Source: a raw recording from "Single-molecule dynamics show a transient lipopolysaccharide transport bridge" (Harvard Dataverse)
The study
The authors put a fluorescent label on one subunit at a time (LptA, B, C, D or E) of the machine that carries LPS from the inner to the outer membrane, and film single molecules in bacteria (inferred to be live Escherichia coli). Other recordings in the collection measure spot lifetimes, or use induced LptC variants or LpxC inhibition, with controls.

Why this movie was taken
It is one of many fast recordings made to track each subunit, here LptD, the outer-membrane barrel, in untreated cells. Yellow to white is labelled LptD (tag and dye unknown), seen by TIRF, which lights only the side of each cell next to the coverslip. Blue is cell bodies from one phase-contrast still taken about 33 s earlier and repeated in every frame; it cannot show change and may be slightly offset. There is no stimulus. Frames are 0.10 s apart: the first 150 of 500 (0 to 15.2 s of 51 s). The crop is 30.7 µm wide, 0.080 µm per pixel, smoothed, background-subtracted, at fixed contrast, without bleach or drift correction. Spots can bleach, blink or leave the lit zone; some may be dye on the glass.

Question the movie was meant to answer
How do individual LptD spots behave over time, and do they move or stay in place?

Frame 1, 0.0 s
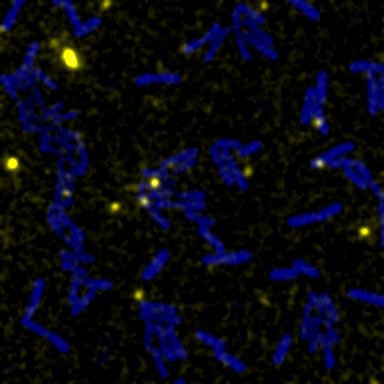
These rod-shaped bacteria, probably *E. coli*, armour the outer leaflet of their outer membrane with LPS, which is made at the inner membrane and must cross the periplasm. From other work, LptB2FG uses ATP to extract LPS and pass it through LptC and a bridge of LptA to LptD, a β-barrel plugged by the lipoprotein LptE, which inserts it into the cell surface. LptD should therefore be the fixed end of the route: outer-membrane barrels are held in protein islands that restrict their lateral movement, whereas inner-membrane proteins generally roam the cell (PMC5852019). Docking to a bridge anchored in the inner membrane could restrain LptD further. Following single LptD molecules in untreated cells tests whether this terminus stays in place.

At this moment, the cells lie singly or in small clusters and chains, and only a few carry a distinct LptD spot: two in the central cluster, one in the long chain, and a few toward cell ends, the two clearest of these 0.6 and 1.1 µm from the nearest tip. Most show none, so the visible label is sparse, probably because few molecules are labelled, still unbleached and in the lit zone; it doesn't mean those cells lack LptD, which is essential. Several of the brightest spots lie off any cell, including one large elongated patch, and are probably dye or debris on the glass. One frame cannot reveal mobility, but those off-cell spots offer a useful immobile comparison.

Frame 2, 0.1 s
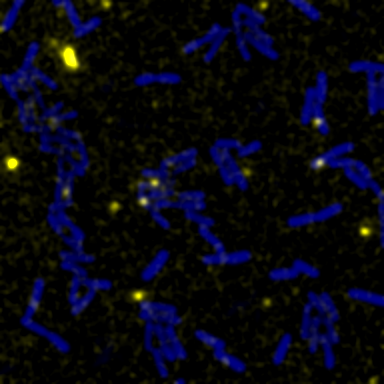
The LptD spots that were clear at the start hold their places over this first 0.1 s. The two in the central cluster, the one in the long chain and those near cell ends stay within about 0.1 µm, no more than smoothing and photon noise could produce. That is what a barrel confined in the crowded outer membrane should do, but the test is still weak. A membrane protein diffusing at 0.1 µm²/s, a rate typical of mobile inner-membrane proteins in other work, would move only about 0.2 µm in this time.

The upper LptD spot in the central cluster dims without shifting. Off-cell spots also fluctuate, one fading and another brightening, so the dimming probably reflects the dye or its detection rather than LptD leaving its site. The faint new haze over the upper chain is too close to background to count as LptD arriving.

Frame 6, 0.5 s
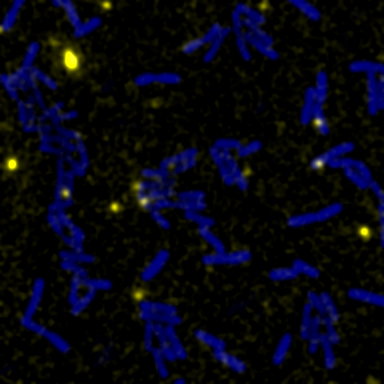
The upper LptD molecule in the central cluster goes dark: its spot holds its site brightly through 0.3 s, falls to about a quarter of that brightness at 0.4 s and is at background by 0.5 s. A sudden loss without prior movement suggests one dye bleaching or blinking, perhaps part-way through an exposure, not LptD diffusing away. A faint spot at the cluster's left edge is clearer by 0.5 s, but it lies about 1.5 µm away and weak signal was already there, so it is probably a different molecule. Covering that distance in 0.1 to 0.2 s would need several µm²/s, implausible for an outer-membrane barrel.

The lower cluster spot, the one in the long chain and the two on cells to the right stay within about 0.1 µm. A mobile inner-membrane protein at 0.1 µm²/s would typically spread about 0.4 µm in this time, so confinement is now better supported, though these frames cannot say whether the outer membrane or the Lpt bridge imposes it.

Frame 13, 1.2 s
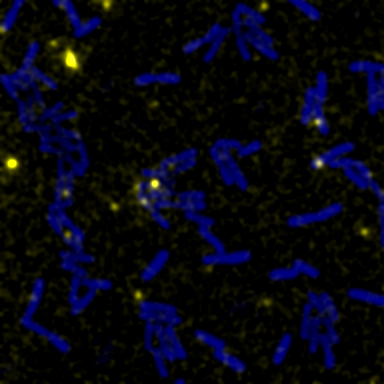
The LptD label in the upper central cluster comes back at the site where it vanished: a faint spot returns by 0.6 s, fluctuates, then is bright at 1.2 s, within about 0.1 µm of its old position. Reversible dark periods point to blinking, so my earlier suggestion of bleaching no longer fits, unless a second labelled molecule shares the site. If it is the same molecule, LptD stayed put even while unseen.

The lower cluster spot, the long-chain spot and the two on cells to the right also hold position, varying in brightness. A protein moving freely at 0.1 µm²/s would typically have spread about 0.7 µm since the start, so confinement gains support.

A spot farther down the long chain becomes clear from about 0.7 s without a visible approach, probably a label switching on, though it lies near a gap between cells and could be dye on glass. Off-cell spots flicker too, so brightness changes need not reflect Lpt assembly or release.

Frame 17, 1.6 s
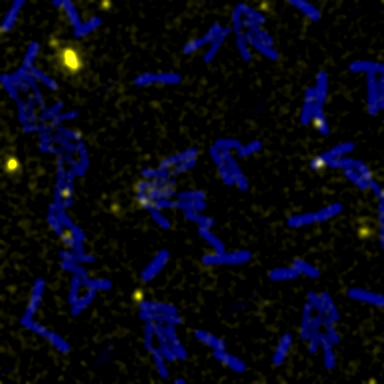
The upper LptD label in the central cluster goes dark a second time without leaving its site. It is dimmer from 1.3 to 1.5 s, still within about 0.1 µm of the same position, and absent at 1.6 s. With the earlier recovery there, this again favours blinking, though bleaching is possible until the signal returns. The drop through an intermediate brightness could mean two labels at one site, but a single fluctuating dye would look similar.

The faint haze left over these cells could hide a fast-moving molecule blurred during exposure, but there is no trackable spot leaving the site, and cell background is the simpler explanation.

The lower cluster LptD spot also varies in brightness, while the long-chain spot and the two on cells to the right persist in place. Their continued confinement is consistent with stationary outer-membrane barrels. An off-cell spot beside the cluster brightens briefly at 1.4 s, so these flickers need not report changes in the Lpt bridge.

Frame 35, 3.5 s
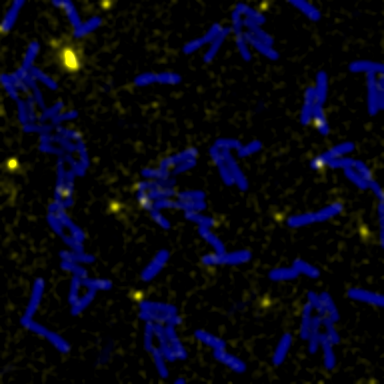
A new spot switches on over a lone cell on the right, about 1.1 µm in from one pole: it is dark through 1.7 s, bright and fixed at one site from 1.8 to 2.2 s, and dark again from 2.3 s. If it is labelled LptD, a blinking or bleaching dye is likelier than a barrel arriving and leaving, since outer-membrane barrels are inserted stably. Free dye touching down briefly is also possible, as new off-cell spots appear by 3.5 s.

The upper central cluster lights again near its earlier site at 3.2 s, weakly and for a single frame, which favours blinking over bleaching, though a neighbouring molecule could be responsible. The farther long-chain spot has gone dark without visible displacement, after about 1.6 s in place.

Meanwhile the lower cluster LptD, the nearer long-chain spot and the two on cells to the right hold position to about 0.1 µm. At 0.1 µm²/s they would typically have spread about 1 µm since the start; their mobility is probably below a few thousandths of a µm²/s. Immobility alone cannot show bridge engagement.

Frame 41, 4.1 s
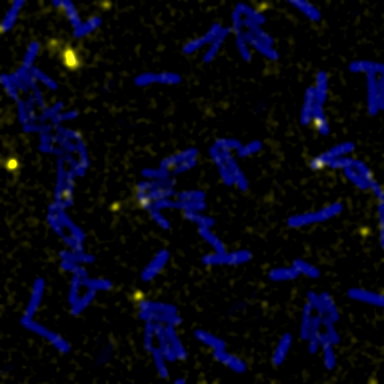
The persistent LptD molecules remain confined through 4.1 s: the lower central-cluster spot, the nearer long-chain spot and the two on cells to the right keep their sites. The long-chain spot dims, and its apparent centre varies by about 0.1 to 0.2 µm without a sustained direction. Fewer detected photons explain that wobble more simply than the barrel moving.

In the tail of the central cluster, a label beside a junction between cells brightens sharply at 3.7 s from a faint signal, dims over the next two frames and is lost by 4.0 s without leaving its site. This could be one blinking LptD label, but a dye molecule sticking briefly to the glass remains possible because the spot sits at the cell edge. Off-cell spots behave similarly: one near a lone cell on the right fades out by 4.1 s. Labels therefore switch on and off faster than any visible LptD movement, so spot duration here cannot be read as the lifetime of an Lpt bridge.

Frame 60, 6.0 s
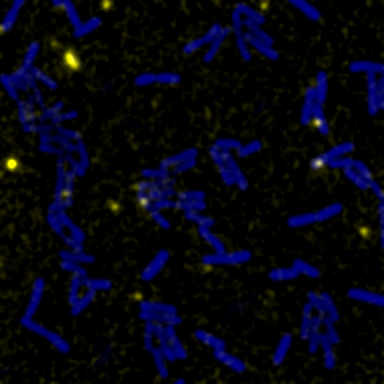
The labelled LptD molecules remain confined over this 1.9 s. The lower central-cluster spot, the nearer long-chain spot and the two on cells to the right end within about 0.1 µm of where they began, no more displacement than the off-cell spots show. At 0.1 µm²/s, a protein would typically have spread about 1.5 µm since the start, so long-range diffusion is probably around 0.001 µm²/s or less. LptD could still jiggle within a patch too small to resolve, as the barrel FepA does within a radius of about 0.2 µm (PMC5147803). Dye on glass would look equally still, so the spots at cell edges are weaker evidence than those over cell bodies.

The long-chain LptD label brightens at 5.1 s, weakens at 5.7 s and persists at 6.0 s without relocating. Elsewhere in the upper long chain a label lights for one frame at 5.6 s, with no approach or departure, too brief to say whether it is LptD or passing dye. Off-cell spots fluctuate too, so dye behaviour explains these changes without any change in the Lpt bridge. Faint signals on the V-shaped cell pair, seen at different places from 4.4 to 5.1 s, are too near background to establish a mobile LptD.

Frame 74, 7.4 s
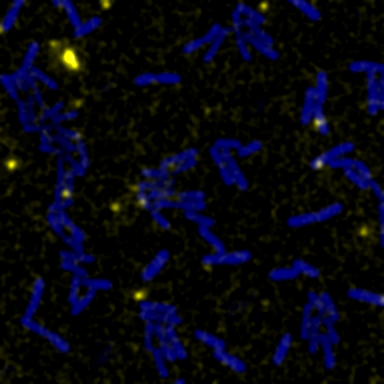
The labelled LptD molecules stay confined to their sites through 7.4 s. The lower central-cluster spot, the nearer long-chain spot and the two on cells to the right each end within about 0.1 µm of where they were at 6.0 s, and an off-cell spot shows an apparent shift of the same size. Localisation error is therefore enough to explain these small differences without any barrel moving.

The lower cluster LptD is weaker at 7.4 s, whereas the long-chain label brightens after a dim spell. Off-cell dye also flickers repeatedly, so neither change implies that LptD has lost or gained an Lpt bridge.

A label on a cell at the right margin is absent at 6.9 s, bright at 7.2 s and dimmer at 7.4 s. It is probably another dye switching on over an already inserted barrel, but the cell continues out of view, so arrival from there or brief dye adsorption cannot be excluded.

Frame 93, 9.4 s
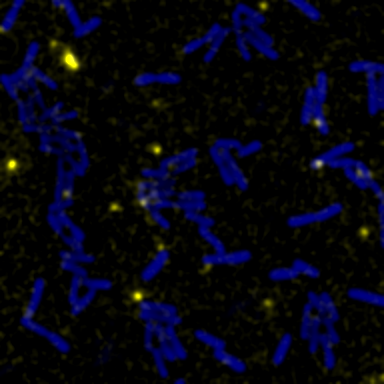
The persistent LptD molecules still hold their sites: the lower central-cluster spot, the nearer long-chain spot and the two on cells to the right all end within about 0.1 µm of where they were at 7.4 s. A protein diffusing at 0.1 µm²/s would typically have spread about 1.9 µm since the start, so long-range LptD movement remains undetectable.

Brief labels come and go around these stable sites. The one at the right margin is lost by 7.8 s, one in the upper long chain is seen only at 8.7 and 8.8 s, and another appears on the right-hand chain at 9.4 s, none with a visible approach or departure. Blinking dye on inserted LptD is probable, but a new off-cell spot near the central cluster at 9.4 s keeps brief dye adsorption possible. Another off-cell spot, lit since the start, fades out around 8.3 s and stays dim, as a bleaching dye would. The lower cluster LptD recovers its brightness by 7.8 s in place, so its earlier dimming was not departure.

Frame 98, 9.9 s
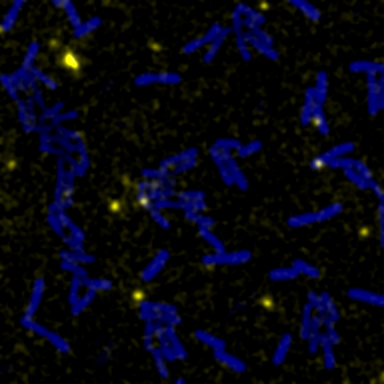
The persistent LptD molecules stay at their sites through 9.9 s, so the outer-membrane end of the LPS route still shows no resolvable movement. The lower central-cluster spot and the two on cells to the right stay within about 0.1 µm, and the lower cluster label is brighter from 9.8 s. The long-chain LptD is weak and blurred, and its apparent centre wobbles by about 0.1 µm without a sustained direction, as expected when few photons are detected.

The label that appeared on the right-hand chain at 9.4 s sinks to near background by 9.5 s with no trackable departure. The new off-cell spot near the central cluster has dropped to about a quarter by 9.5 s and is gone at 9.6 s. Such brief signals fit dye blinking or momentary adsorption better than a barrel entering or leaving the membrane. An off-cell spot beside the long chain dims at 9.7 s, recovers at 9.8 s and dims again at 9.9 s, so label brightness can change within 0.1 s without any Lpt bridge.

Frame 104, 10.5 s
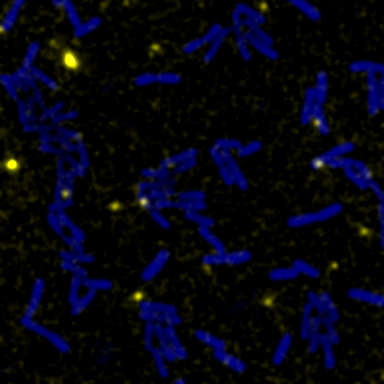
The long-chain LptD is still at its site. Its weak, blurred signal sharpens from 10.1 s and is clear by 10.2 to 10.5 s, centred within about 0.1 µm of where it was. That supports reading its earlier wobble as too few photons rather than barrel movement. The lower cluster LptD and the two on cells to the right also hold position within about 0.1 µm. After 10.5 s, free diffusion at 0.1 µm²/s would typically have carried them about 2 µm, so these barrels remain confined.

The off-cell spots again show what a label can do without an Lpt bridge. One left of the long chain regains full brightness between 9.9 and 10.1 s without moving, one near the central cluster flares at 10.0 s after a weak signal at 9.9 s, and another appears beside the right-hand cell pair from about 10.3 s. Recovery of the long-chain signal therefore probably reflects its dye or its detection, and says nothing about whether LptD gained or lost a bridge.

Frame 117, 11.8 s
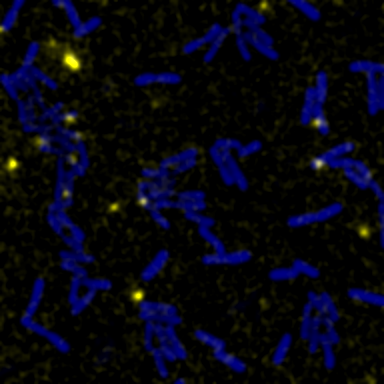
The persistent LptD molecules remain confined: the lower central-cluster spot, the long-chain spot and the two on cells to the right end within about 0.1 µm of their 10.5 s sites. The long-chain label weakens around 10.9 to 11.2 s and recovers in place, so LptD again outlasts a lapse in its signal.

Three spots are clear in the upper long chain at 11.8 s, about 3 µm from one another and all absent at 11.6 s. They do not light in perfect step: the one by a gap between cells is already faint at 11.7 s, when the two at cell edges are still dark. Independent LptD labels may have switched on by chance, but the near coincidence also fits a burst of loose dye or fluorescent material passing or settling there, and membership in the outer membrane is uncertain for all three. Stillness alone would not exclude dye on the glass.

The large off-cell patch changes shape, probably because several dyes in it fluctuate; that can shift an apparent centre without movement.

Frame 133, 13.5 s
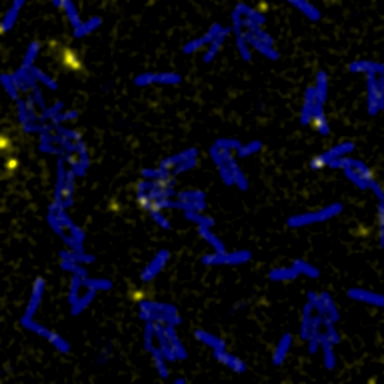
The three labels that lit near 11.8 s in the upper long chain were not one event. Two last a single frame and are gone by 11.9 s with no visible departure, whereas the one by the gap stays at its site to 13.5 s, scattering by about 0.04 µm, despite dimming near 13.0 s. The pair probably reflects blinking or dye touching down briefly. The survivor behaves like a stationary LptD label, though dye on glass at that gap would look the same. Another label flares about 1 µm from one of the lost sites from 12.4 to 12.9 s, fixed in place, and is gone by 13.0 to 13.1 s. A hop is conceivable, but separate molecules are likelier, as half a second of darkness separates them and nothing connects the two sites. Two more brief labels, in the upper long chain and on a cell at the right margin, also come and go between 12.5 and 13.1 s.

The long-standing LptD spots still hold position within about 0.1 µm. At 13.5 s a fainter signal appears about 1 µm from the lower cluster label while it remains lit, so this is a second molecule rather than LptD moving away. A bright off-cell spot also appears at 13.5 s, so such sudden arrivals cannot be taken as new barrel insertion.

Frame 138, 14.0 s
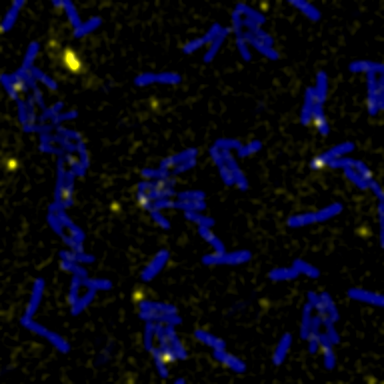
The stable LptD population is unchanged, while other labels come and go around it. The lower central-cluster spot, the long-chain spot and the two on cells to the right keep their sites within about 0.1 µm, and the fainter label by the gap in the upper long chain also stays.

The second signal beside the lower cluster LptD fades by 13.8 s while its neighbour remains lit, with no trackable departure. That supports two separate labels, although the short-lived one could be blinking LptD or dye that touched down briefly.

Two labels then light over cells: one in the upper long chain, faint at 13.9 s and clearer at 14.0 s, and a brighter one in the lower cluster, absent at 13.9 s. Neither shows an approach across the cells, so dyes switching on over already inserted barrels are likelier than LptD diffusing in. Off-cell labels do the same, one vanishing by 13.7 s and a faint one appearing at 14.0 s, so brief dye adsorption remains possible. Later persistence would show only that they are stationary, not that they are bridge-bound.

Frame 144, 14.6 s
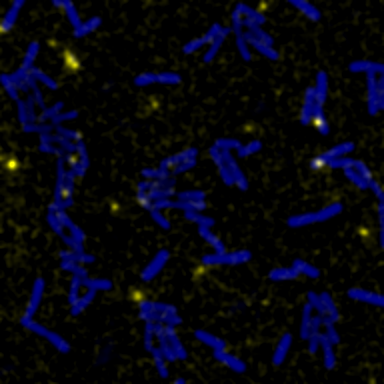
Both labels that had just lit over cells prove short-lived: the one in the upper long chain has nearly gone at 14.1 s, and the brighter one in the lower cluster stays bright at its site at 14.1 s, is weak at 14.2 s and is gone by 14.3 s. Neither leaves a trackable path. Another label lights in the lower part of the long chain from 14.2 to 14.5 s and is lost by 14.6 s in the same way. A newly inserted barrel should remain in the membrane, so a blinking or bleaching dye on LptD, or dye touching down briefly, explains these better than LptD coming and going.

The long-lived LptD spots behave differently. The long-chain spot, the label by the gap and the two on cells to the right keep their sites within about 0.1 µm; the upper right-hand one brightens from 14.4 s. The lower central-cluster label flares at 14.1 s and is at about half its usual brightness at 14.6 s, with its centre within about 0.1 µm throughout.

The large off-cell patch fades over the same interval, probably as several dyes bleach or go dark, while new off-cell spots appear at 14.4 and 14.6 s. Spot lifetimes here therefore still need not report Lpt bridge lifetimes.

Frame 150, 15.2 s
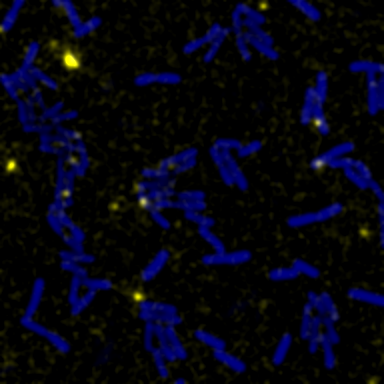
The lower central-cluster LptD label is back to its usual brightness at 14.7 s, so its dip at 14.6 s lasted one frame and never went fully dark, and it stays lit to 15.2 s. A brief fluctuation of the dye on a barrel that never left fits this best. A broader signal at the cluster's left edge, about 1.3 µm away, lights at 15.0 s, drops at 15.1 s and is back at 15.2 s while its neighbour remains lit. Faint signal had been present at this same edge early in the movie, so it is probably a second flickering label there, not a hop, although it lies partly outside the cells and could be dye on glass.

The long-chain LptD, the label by the gap and the two on cells to the right keep their sites within about 0.1 µm; the upper right-hand one returns from a brighter spell to its usual level. Free diffusion at 0.1 µm²/s would typically have spread them about 2.5 µm over 15.2 s, so LptD's long-range mobility is probably below 0.001 µm²/s. Whether crowding or bridge docking holds it remains open.

The off-cell patch partly recovers, so its last fading was at least partly reversible darkening rather than bleaching. An off-cell spot that had been lit since 14.4 s vanishes at 15.1 s.

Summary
From other work, LptB2FG uses ATP to push LPS through LptC and a bridge of LptA to LptD, the outer-membrane barrel that, with LptE, inserts LPS into the cell surface. In this untreated field, four labelled LptD spots kept their sites throughout: the lower central-cluster spot, the long-chain spot and two on cells to the right. Their positions scattered by only about 0.03 µm on each axis from 0 to 15.2 s, the same as spots on bare glass.

These four fluctuated but never went fully dark; the lower cluster label, for example, halved for one frame at 14.6 s and recovered in place. Others were less steady. The upper cluster label fell at 0.4 s, was dark at 0.5 s, bright again at its site by 1.2 s, and dark at 1.6 s. Other labels lasted one to a few frames with no visible approach or departure, including two of three that lit near 11.8 s; the third, by a gap between cells, stayed to 15.2 s. Off-cell spots flickered similarly, so dye blinking and bleaching, with some brief adsorption, probably explain most changes. Nothing visible reported bridge assembly or LPS flow.

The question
This movie answers the question partly. The trackable LptD spots stay in place: their mean squared displacement rises by about 0.001 µm² or less between 0.1 and 10 s, so their long-range mobility is probably below 0.0001 µm²/s, whereas free diffusion at 0.1 µm²/s would typically give about 2.5 µm over the movie.

Dye on glass looks equally still, and here that matters: five equally persistent compact spots lie off cells, and random placement would put about two of the nine over cells, against four seen. This field alone therefore cannot prove that each still spot is LptD. A companion LptD recording supports the reading, because all 13 of its persistent spots lie over cells and its spots rarely move, whereas labelled LptC in another recording often steps more than 0.24 µm between frames (about a fifth of steps, against 2% here).

The brief labels stayed put while lit, but most are too short to class as mobile or still, and a fast molecule could blur into the cell haze. Blinking prevents reading bridge lifetimes. Immobility cannot separate bridge docking from outer-membrane crowding, since island crowding alone holds other barrels, and an inner-membrane protein linked to such barrels becomes as slow as they are (PMC5852019).

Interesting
1. The two persistent spots on cells to the right lie 0.6 and 1.1 µm from the nearest cell tip, not in the polar caps. Growing *E. coli* segregates older outer-membrane proteins toward the poles (PMC9242858), but these few spots neither support nor exclude that for LptD, and the phase image may be offset. Mapping many molecules along outlined cells, with pulse-labelled LptD, would test it.

2. The upper central-cluster site lit repeatedly and passed through intermediate brightness (0 to 1.6 s, weakly again at 3.2 s). One blinking dye is the simplest reading, but two LptD molecules could share a small outer-membrane protein island. Confidence in a shared site is low. Counting bleaching steps and two-colour labelling of LptD would distinguish these.

3. Brief labels are more concentrated over cells than chance predicts: 16 of 28 brief sites fall on the quarter of the field that cells cover, where about 7 would be expected. Many are therefore probably cell-bound tagged LptD with a dye that blinks or bleaches, or loosely held protein, rather than dye landing on glass. Confidence is moderate. Comparing untagged cells, fixed cells and several laser powers would test this; lifetimes that scale with exposure would indicate photophysics.

